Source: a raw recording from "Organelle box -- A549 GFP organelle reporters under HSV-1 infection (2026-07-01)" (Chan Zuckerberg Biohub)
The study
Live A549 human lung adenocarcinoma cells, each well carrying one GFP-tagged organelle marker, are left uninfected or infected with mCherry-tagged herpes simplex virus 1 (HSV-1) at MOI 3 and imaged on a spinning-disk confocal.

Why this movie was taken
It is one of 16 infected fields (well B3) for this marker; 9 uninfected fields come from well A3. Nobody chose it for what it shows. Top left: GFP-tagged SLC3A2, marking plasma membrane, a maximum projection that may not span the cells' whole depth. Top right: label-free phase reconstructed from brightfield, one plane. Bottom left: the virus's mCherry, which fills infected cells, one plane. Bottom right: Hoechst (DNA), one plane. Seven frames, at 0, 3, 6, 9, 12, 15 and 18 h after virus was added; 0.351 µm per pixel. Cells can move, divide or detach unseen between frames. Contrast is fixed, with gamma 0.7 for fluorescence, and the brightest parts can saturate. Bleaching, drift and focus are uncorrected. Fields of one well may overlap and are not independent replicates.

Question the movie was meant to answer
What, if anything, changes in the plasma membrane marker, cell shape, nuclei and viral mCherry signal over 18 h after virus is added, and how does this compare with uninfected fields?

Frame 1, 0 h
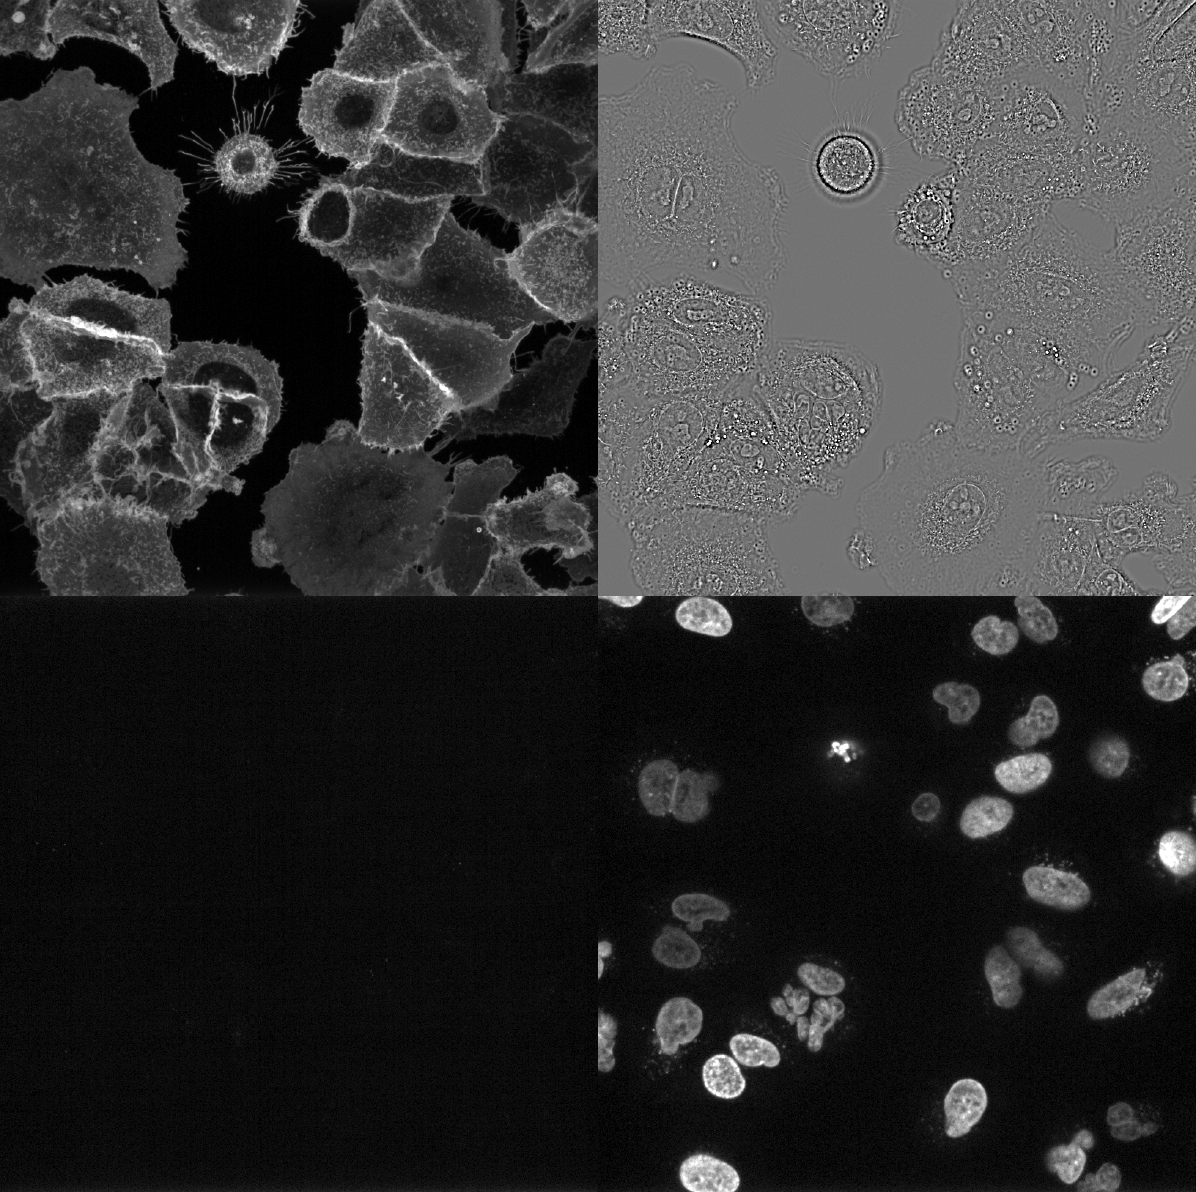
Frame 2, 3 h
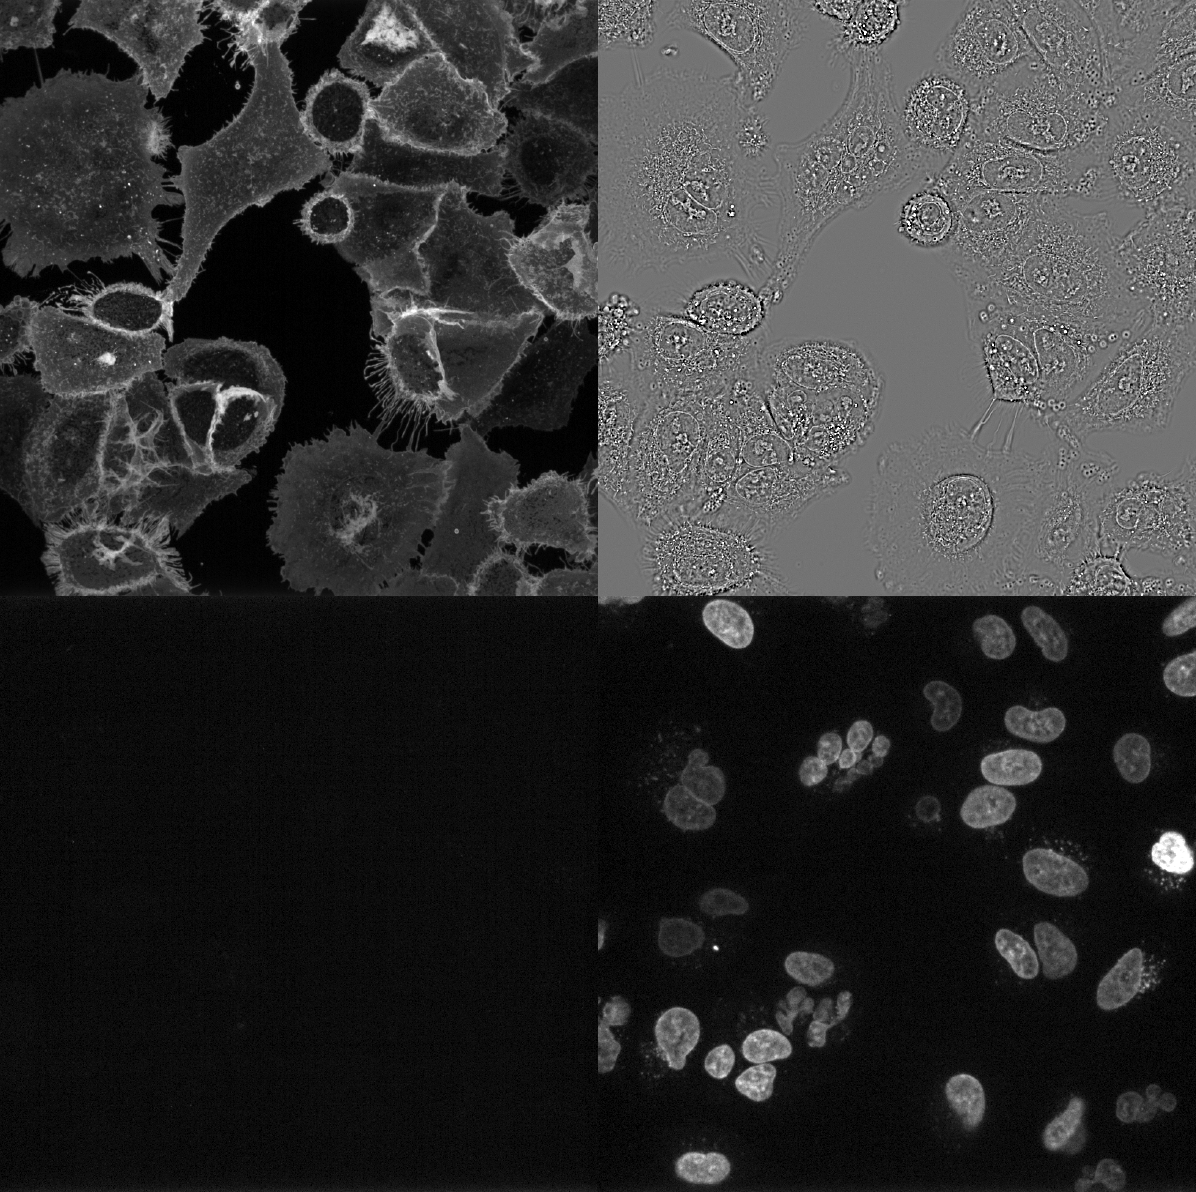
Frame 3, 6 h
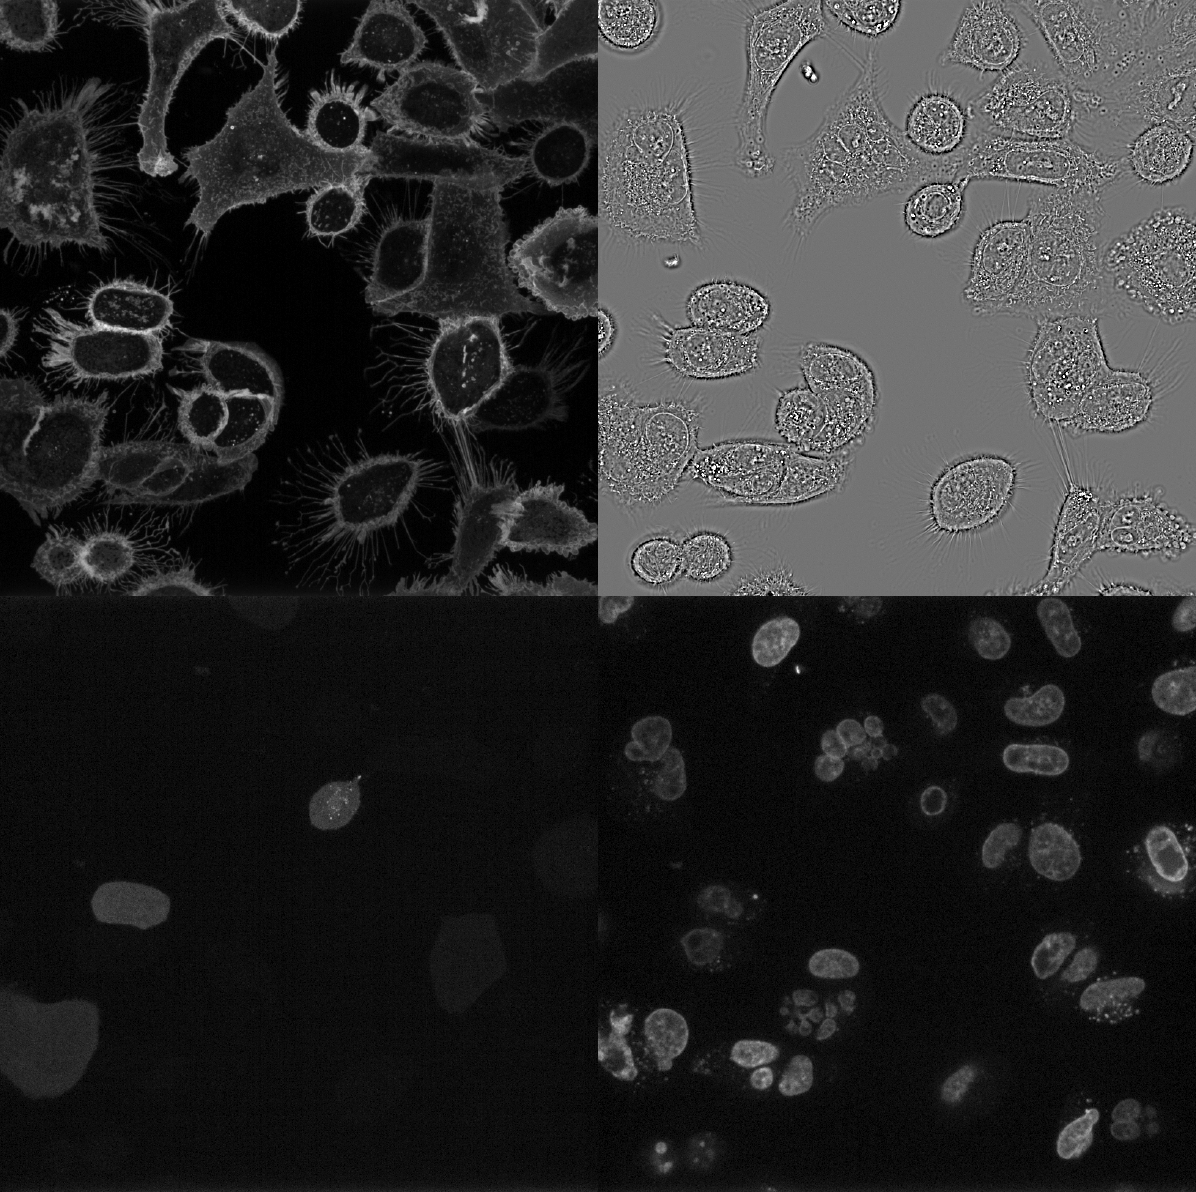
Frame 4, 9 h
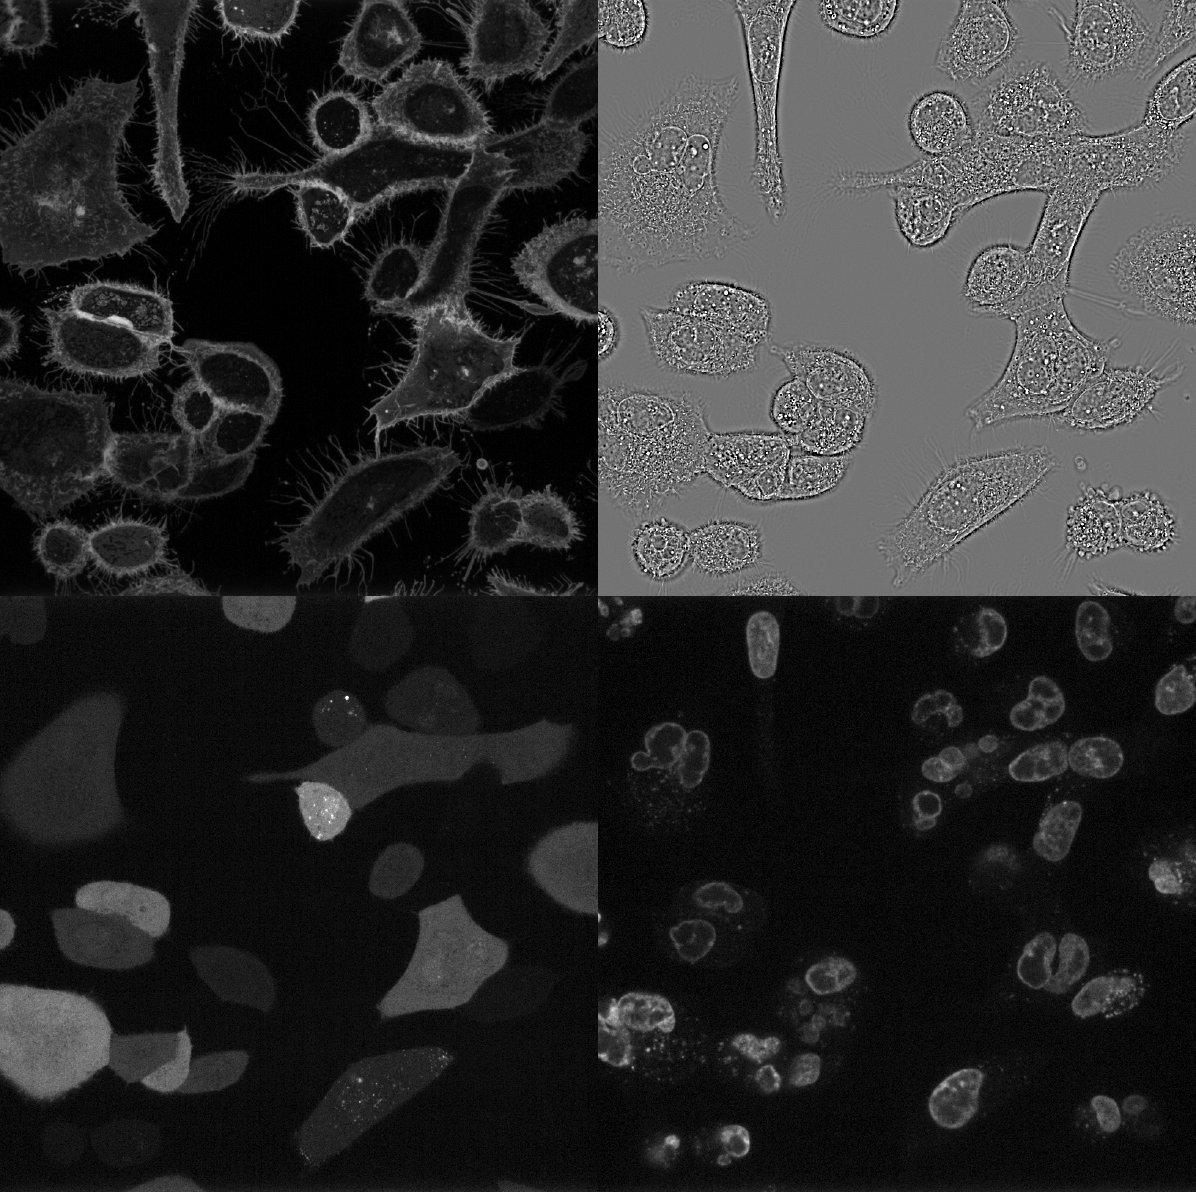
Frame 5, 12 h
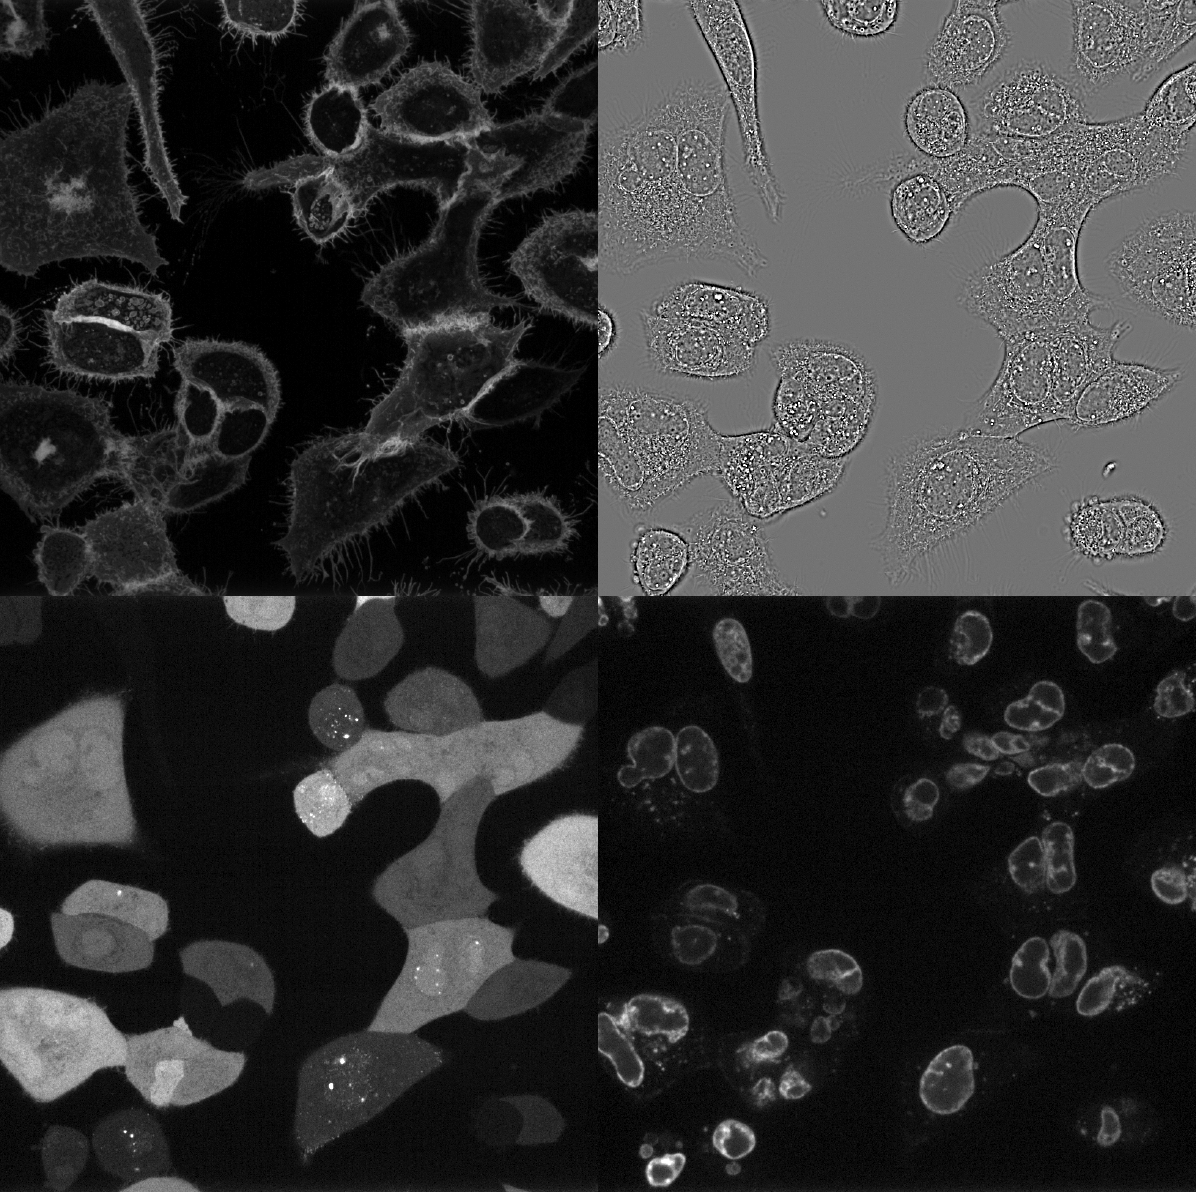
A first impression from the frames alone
Cells contract before the viral reporter appears, then some re-spread while expressing it. Frames: between 3 and 6 h spread cells withdrew and left halos of SLC3A2-positive retraction fibres, mostly without detectable mCherry. By 9 h the lower-centre cell had re-spread as a flat spindle with faint mCherry. The earlier notes report no such loss of cover in three uninfected fields. Knowledge: classical HSV rounding is usually described as progressive. Inference: this may be a transient entry or immediate-early response, such as a pulse of actomyosin contraction, separate from late rounding. Inoculum handling in the one infected well is an equal rival.

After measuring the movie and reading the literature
Herpes-infected cells draw in before reporter shows
In three filmed areas of one herpes-infected well, lung cancer cells pulled in their edges between 3 and 6 hours, mostly before the virus's red reporter was visible, while cells in three uninfected areas kept spreading; at least two of the infected cells then partly flattened again while making the reporter.

The tests that would establish cause are missing: one infected well, no virus-free inoculum, no UV or entry-null virus, no ROCK inhibitor, 3 h sampling. The one cell-level test I could run for re-spreading came out against a general claim: an area rebound is called as often in control cells (17 of 23 contraction calls) as in infected cells (31 of 38).

What is seen is a field-wide withdrawal. In 3 of 3 infected fields cover drops between 3 and 6 h (0.79 to 0.55, 0.63 to 0.53, 0.69 to 0.54), leaving SLC3A2-positive retraction fibres; in 0 of 3 uninfected fields does it drop. The independent phase measure falls as well, so GFP dimming and the maximum projection cannot explain it; frame shifts are small. mCherry and phase are single planes, so a weak reporter out of plane could be missed.

The withdrawal mostly precedes visible reporter. At 6 h 9-14% of the field is above the mCherry threshold against 57-70% at 15 h. The left cell contracts with no signal (-0.4) and is 26.9 at 9 h; the lower-centre cell is at the detection limit (2.7), not strictly negative. In hand-linked cells contraction is called earlier than onset in 19 of 23, but such calls also occur in 23 of 54 control cells, so I rely on the field measure. Later contraction goes with later onset only under some thresholds (rho 0.23-0.52, p 0.005-0.31). Two neighbours contracting at 9 h rather than 6 h, before any red, hint that timing is set cell by cell. Handling is weakened, not excluded.

Re-spreading is measured in two isolated cells: 1418 to 2205 um2 and 2307 to 2914 um2 from 6 to 9 h, in place, while mCherry rises. The fields do not recover, and the lower-left pair barely re-spreads.

The best reading is early HSV-1 cytopathic contraction with a lagging reporter. That viral genes are already active is inferred from falling Hoechst and GFP; a contractile pulse is untested.

There is no source paper. Vaccinia's contraction and re-spreading is the nearest published case (PMC5425256), and HSV-1 rounding around gC reporter onset is known (PMC7948757). What may be new is partial re-spreading in HSV-1 infection, on two cells. It needs frequent imaging with mock and entry-null virus in replicate wells.

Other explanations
1. Inoculum or medium handling, or a well effect (about 20%). For: one infected well, no mock inoculum recorded. Against: cover is nearly flat at 0-3 h and falls at 3-6 h; a few cells contract only at 6-9 h (2 checked by eye). The timing link that would exclude it is threshold-dependent, so it stays open.
2. Ordinary HSV rounding with a late or slow reporter. This overlaps the favoured account and may be all of the contraction half (about 60%). PMC7948757 sees rounding once gC-mCherry appears, after ICP0. The promoter here is not given.
3. Entry or envelope signalling without gene expression (about 10%). Against: delay of 3 h or more for most of the field. No entry-null or UV control.
4. Re-spreading as ordinary motility, neighbours moving in, or measurement error (about 50% for the general claim). For: an area rebound of 1.4-fold or more is called in 31 of 38 contracted infected cells but also in 17 of 23 control calls, so the count does not discriminate. Against, for two cells only: both re-flatten in place in GFP and phase.
5. Mitotic rounding: unlikely; the contracted nuclei viewed are not condensed.
6. GFP dimming, focus, drift: cannot account for the field result, since phase falls too and shifts are a few pixels.

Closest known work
PMC5425256 (opened), nearest: vaccinia contracts HeLa cells, maximal about 3 h 40 min, after which they begin to re-spread; F11-RhoC-ROCK. Same: early contraction then re-spreading by cell area. Differs: a poxvirus and its own protein, frequent sampling, blebbing, mutants tested.
PMC7948757 (opened): HSV-1 eYFP-ICP0/gC-mCherry in HFF; cells start to round at stage 3, when gC-mCherry appears. Same: rounding tied to expression. Differs: no area tracks and no re-spreading in the passages read.
PMC8500954 (opened): HSV-1 raises RhoA activity and stress fibres in trabecular meshwork cells at 12 h. Differs: later, fixed cells.
PMC3185701 (opened): review; sustained RhoA activation during HSV-1 infection of CHO-nectin-1 cells. A possible route only.
PMC6249643 (opened): vaccinia shrink-and-recover volume cycles; HSV-1 shown as late optical change in the passages read.
PMC5676043 (opened): single-cell HSV-1 time-lapse; no contract-and-re-spread sequence in the passages read.
Left as possibly new: partial re-spreading of HSV-1-infected cells during reporter expression, resting on 2 measured cells.

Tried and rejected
Against my reading: (a) per-cell contraction is called in 23 of 54 control cells (9/18, 5/15, 9/21) against 38 of 44 infected (14/15, 12/16, 12/13); rebound in 17 of 23 and 31 of 38, no useful difference. In controls these calls conflict with rising cover, so they probably reflect crowding, division and watershed borders. (b) In an earlier, coarser tracking, controls gave 0, 0 and 0.08 of cells below 0.6 at 6 h; few tracks, and the stricter comparison in a check supersedes it. (c) The contraction-onset correlation falls to 0.24, p 0.31, under a stricter contraction cut. (d) 6 of 30 hand-linked cells show no contraction at the 0.65 cut. (e) One contracted cell never filled with diffuse mCherry by 18 h. (f) No net re-cover of the fields.
Method faults: the first cover measure filled real gaps; first watershed areas leaked (7353 um2 for a small round cell); the tight mask shrinks dim cells, for example B3_13 f; mCherry background fails in confluent controls. One planned search on immediate-early toxicity was refused.

